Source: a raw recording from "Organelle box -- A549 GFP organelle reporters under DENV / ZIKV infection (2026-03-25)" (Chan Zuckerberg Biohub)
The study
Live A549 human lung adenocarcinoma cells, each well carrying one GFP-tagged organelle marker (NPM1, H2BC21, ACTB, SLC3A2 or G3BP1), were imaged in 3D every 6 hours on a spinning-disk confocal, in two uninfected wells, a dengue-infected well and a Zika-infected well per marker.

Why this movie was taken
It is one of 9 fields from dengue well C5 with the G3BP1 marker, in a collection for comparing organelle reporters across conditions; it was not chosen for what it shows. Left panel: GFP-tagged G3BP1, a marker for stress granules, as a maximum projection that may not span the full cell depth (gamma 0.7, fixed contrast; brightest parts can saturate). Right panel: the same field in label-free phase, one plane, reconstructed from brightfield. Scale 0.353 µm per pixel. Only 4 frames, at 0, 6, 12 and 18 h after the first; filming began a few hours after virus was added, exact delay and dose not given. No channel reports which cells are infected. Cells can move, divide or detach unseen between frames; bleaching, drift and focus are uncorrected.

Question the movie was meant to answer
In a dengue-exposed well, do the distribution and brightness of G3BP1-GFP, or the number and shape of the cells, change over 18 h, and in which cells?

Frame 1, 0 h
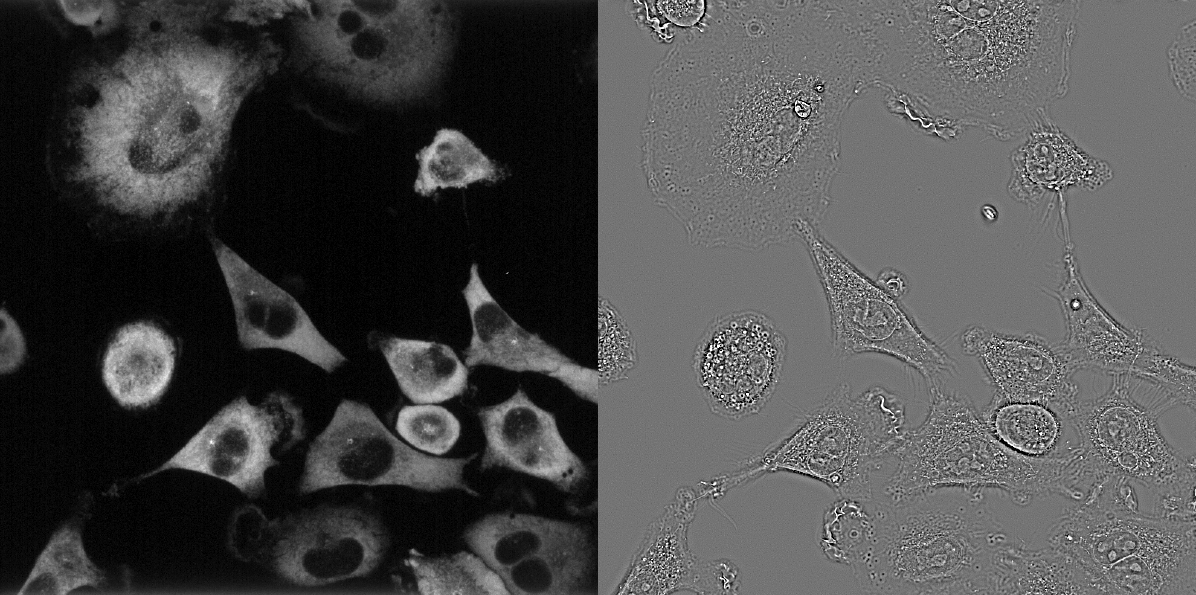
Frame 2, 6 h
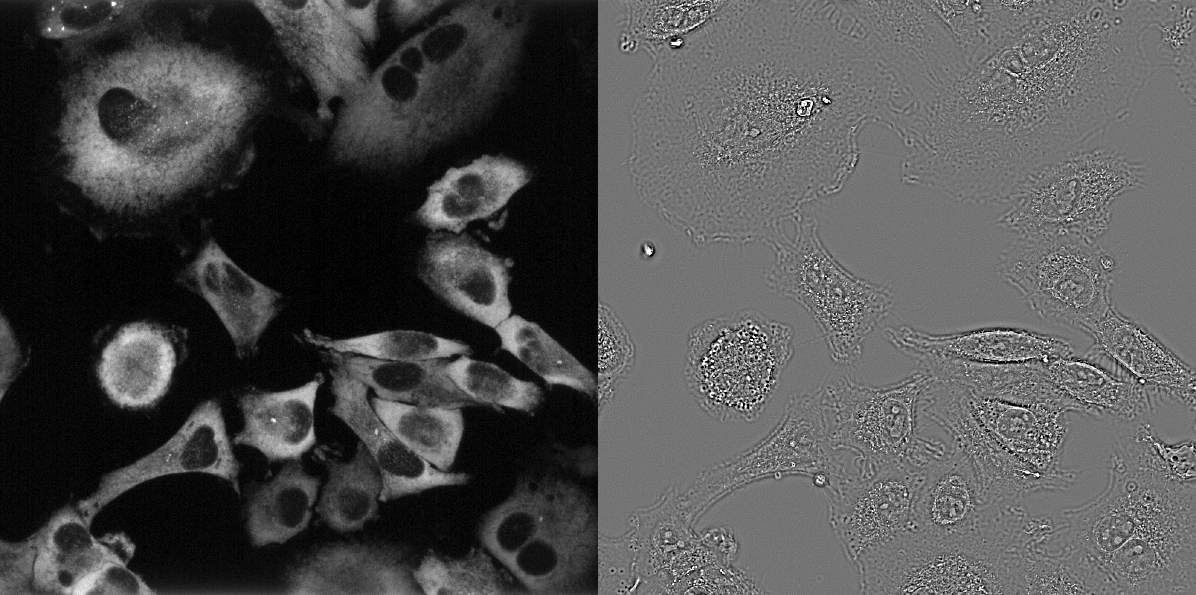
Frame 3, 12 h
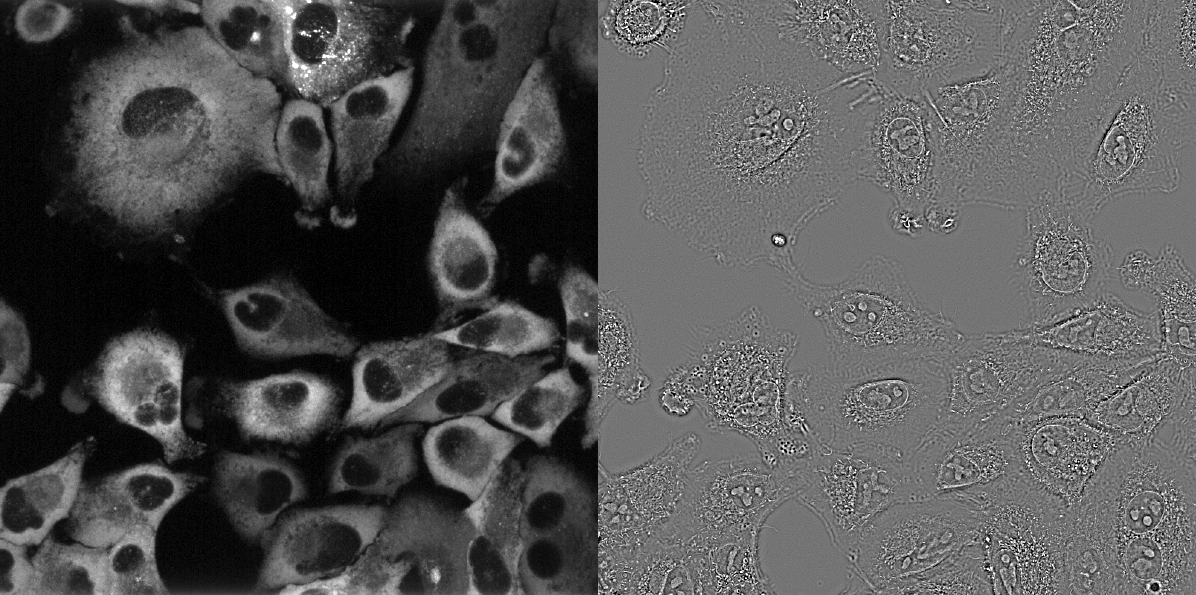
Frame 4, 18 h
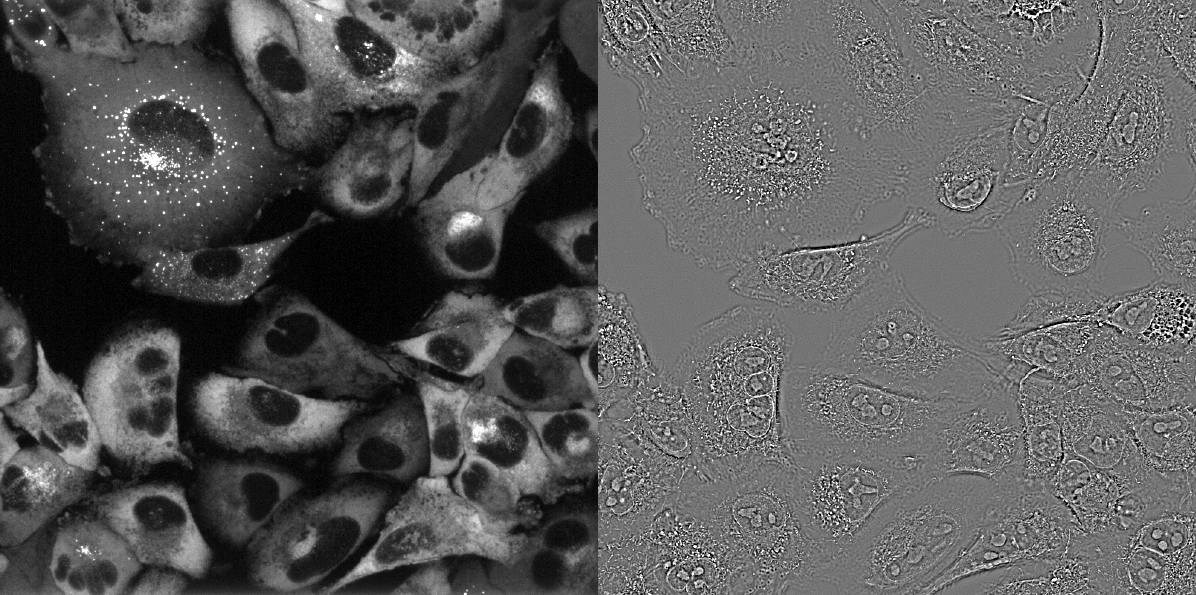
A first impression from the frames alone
A very large cell switches from fully dispersed G3BP1 to about 140 round foci within 6 h. The cell is smooth at 0, 6 and 12 h and densely granular at 18 h. The earlier measurements show dispersed signal near the nucleus down by about a fifth with summed signal hardly changed, which fits redistribution of existing protein rather than new expression. Foci are small, round and well separated even far from the nucleus, so they could be stress granules or RNase L-dependent bodies. The late onset would suit accumulated viral RNA, but infection of this cell is unknown.

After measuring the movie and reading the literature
Stress-protein specks appear suddenly in virus-exposed cells
In a well given dengue virus, one very large cell with evenly spread G3BP1 gained at least 139 small bright specks between 12 and 18 hours; dense groups of such specks appeared in all 4 virus-well fields checked and in neither of 2 uninfected fields, which resembles a known antiviral response whose cause was not tested here.

Untested first: no channel shows infection, RNA or RNase L, and no knockout exists here, so the cause is inferred.

What is seen: one broad, flat A549 cell in the dengue well keeps G3BP1-GFP dispersed at 0, 6 and 12 h and is full of bright round foci at 18 h. The counts are 0, 1, 0 and then at least 139, matching the first reader's figure. Apparent diameter is about 0.8 µm, close to what the pixels resolve. Total signal rises 5% and diffuse level falls 18%, with 553 saturated pixels. Redistribution fits, though new protein is not excluded. The diffuse signal also moves outward, and the centre was dimming before foci formed, so capture by foci is not the whole story.

Size is not the point. Dense clusters of foci occur in 4 of 4 virus-well fields, including in ordinary cells, and 0 of 2 uninfected fields. A looser criterion also scores in controls, and raw foci counts overlap. A four-nucleus dengue cell goes from dispersed through finely granular to large foci. There is one well per virus, so exposure and well cannot be separated fully.

Which granule? Published work describes RNase L-induced bodies as small and spherical, stress granules as larger and irregular, and A549 cells as usually activating RNase L first. It also reports that RNase L raises nuclear G3BP1. I tested this: 18 foci-rich nuclei from three other fields had a nuclear/cytoplasmic ratio near 0.31, against 0.17 in 59 foci-poor nuclei and 0.16 in 55 uninfected ones. Against it: the main movie gave none of the 18, the giant cell showed no rise, three early foci-rich nuclei gave 0.20, the detector called four control nuclei foci-rich, and nuclei are not independent. I put RNase L-induced bodies at 65% and stress granules at 20%.

Could processing produce it? Focus and display cannot easily make foci in one cell while others in the frame stay unchanged. The maximum projection could distort counts, diameters, outward spread and the nuclear ratio.

The archive has no paper. The nearest opened paper, PMC11234502, already describes these bodies for these viruses; what remains is a live before/after record. One weak lead: nucleoli look ring-like or broken in 2 of 3 cells inspected closely as foci appear, unclear in the third, judged by eye. The archive's NPM1 wells could test it. RNase L and PKR knockouts, TIA1, and viral RNA staining in the filmed cell would decide the rest.

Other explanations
1. Canonical PKR/p-eIF2a stress granules: about 20%. For: G3BP1 marker, virus wells. Against: small round shape, nuclear ratio in 18 nuclei of three other fields, published A549 preference. Not excluded: some virus-well cells show large blotchy perinuclear aggregates, and size is near resolution.
2. Other virus-linked assemblies holding G3BP1, for example around dsRNA foci (a check describes these, without G3BP1 shown): about 5%.
3. Non-viral stress or a well effect (light, crowding, dying neighbours): about 5%. Against: no dense clusters in 2 of 2 uninfected fields, which include large flat cells. Single virus wells keep it open.
4. Overexpression-driven condensation: about 2%. Against: sum +5%, diffuse level down; saturation makes the sum a lower bound.
5. Autofluorescent or phase-dense organelles: about 2%. Against: no registration peak between 69 isolated foci and phase-bright bodies (zero-shift -0.9, map SD 1.5), with one phase plane only.
6. Projection, focus, display or saturation: about 1% for the existence of foci (fixed contrast, absent in three frames of the same cell, other cells unchanged). It could alter counts, diameters, outward spread and nuclear ratio.

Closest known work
Nearest: PMC11234502 (opened; review): RLBs are small, spherical and contain G3BP1, and are seen in several flavivirus infections; sfRNA of DENV, ZIKV and WNV enters RLBs; A549 cells commonly activate RNase L before PKR. Same: viruses, cell line, marker, shape. Left as new: only a live before/after record of single cells at 6 h spacing.
PMC7008361 (opened, passages): defines RLBs in A549 and films them live (U-2 OS GFP-G3BP1; A549 mRuby-2-PABPC1) after poly(I:C). Differs: dsRNA rather than virus in the passages read.
PMC9651596 (opened, passages): RNase L raises nuclear G3BP1 after poly(I:C) in A549; nuclear PABPC1 rises in DENV2-infected A549 scored by RLBs at 48 h. Differs: fixed cells, G3BP1 measured with poly(I:C).
PMC8177694 (opened; passages found did not cover G3BP1; abstract: dengue, RNase L, heterogeneous mRNA export block).
PMC9058542 (opened, passages): nucleolar structure depends on RNA when RNase L is placed in the nucleus; a different manipulation.
PMC6613768 (abstract only): ZIKV disrupts arsenite-induced SGs and redistributes SG proteins.

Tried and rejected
Smooth cytosol in foci-bearing cells: tile texture was lower near foci in 3 of 4 testable frames (0.039 vs 0.084 main 18 h; 0.043 vs 0.084 and 0.057 vs 0.090 ZIKV; DENV_0 p=0.10). It failed in perinuclear rings (0.093 vs 0.093, p=0.85). Within the giant cell it is 0.082, 0.154, 0.100, 0.087, so 18 h equals 0 h; it rises in the DENV_0 (0.094 to 0.123) and ZIKV (0.112 to 0.143) cells. Not claimed.
Foci as phase-bright granules: no registration peak.
Low-threshold whole-field counts rise in controls too, so dense clusters of bright foci were used; at least 5 per cluster is not specific.
Automatic nuclear segmentation missed the giant cell; the hand ROI was inconclusive.
Hand centres in DENV_0 and ZIKV were approximate.

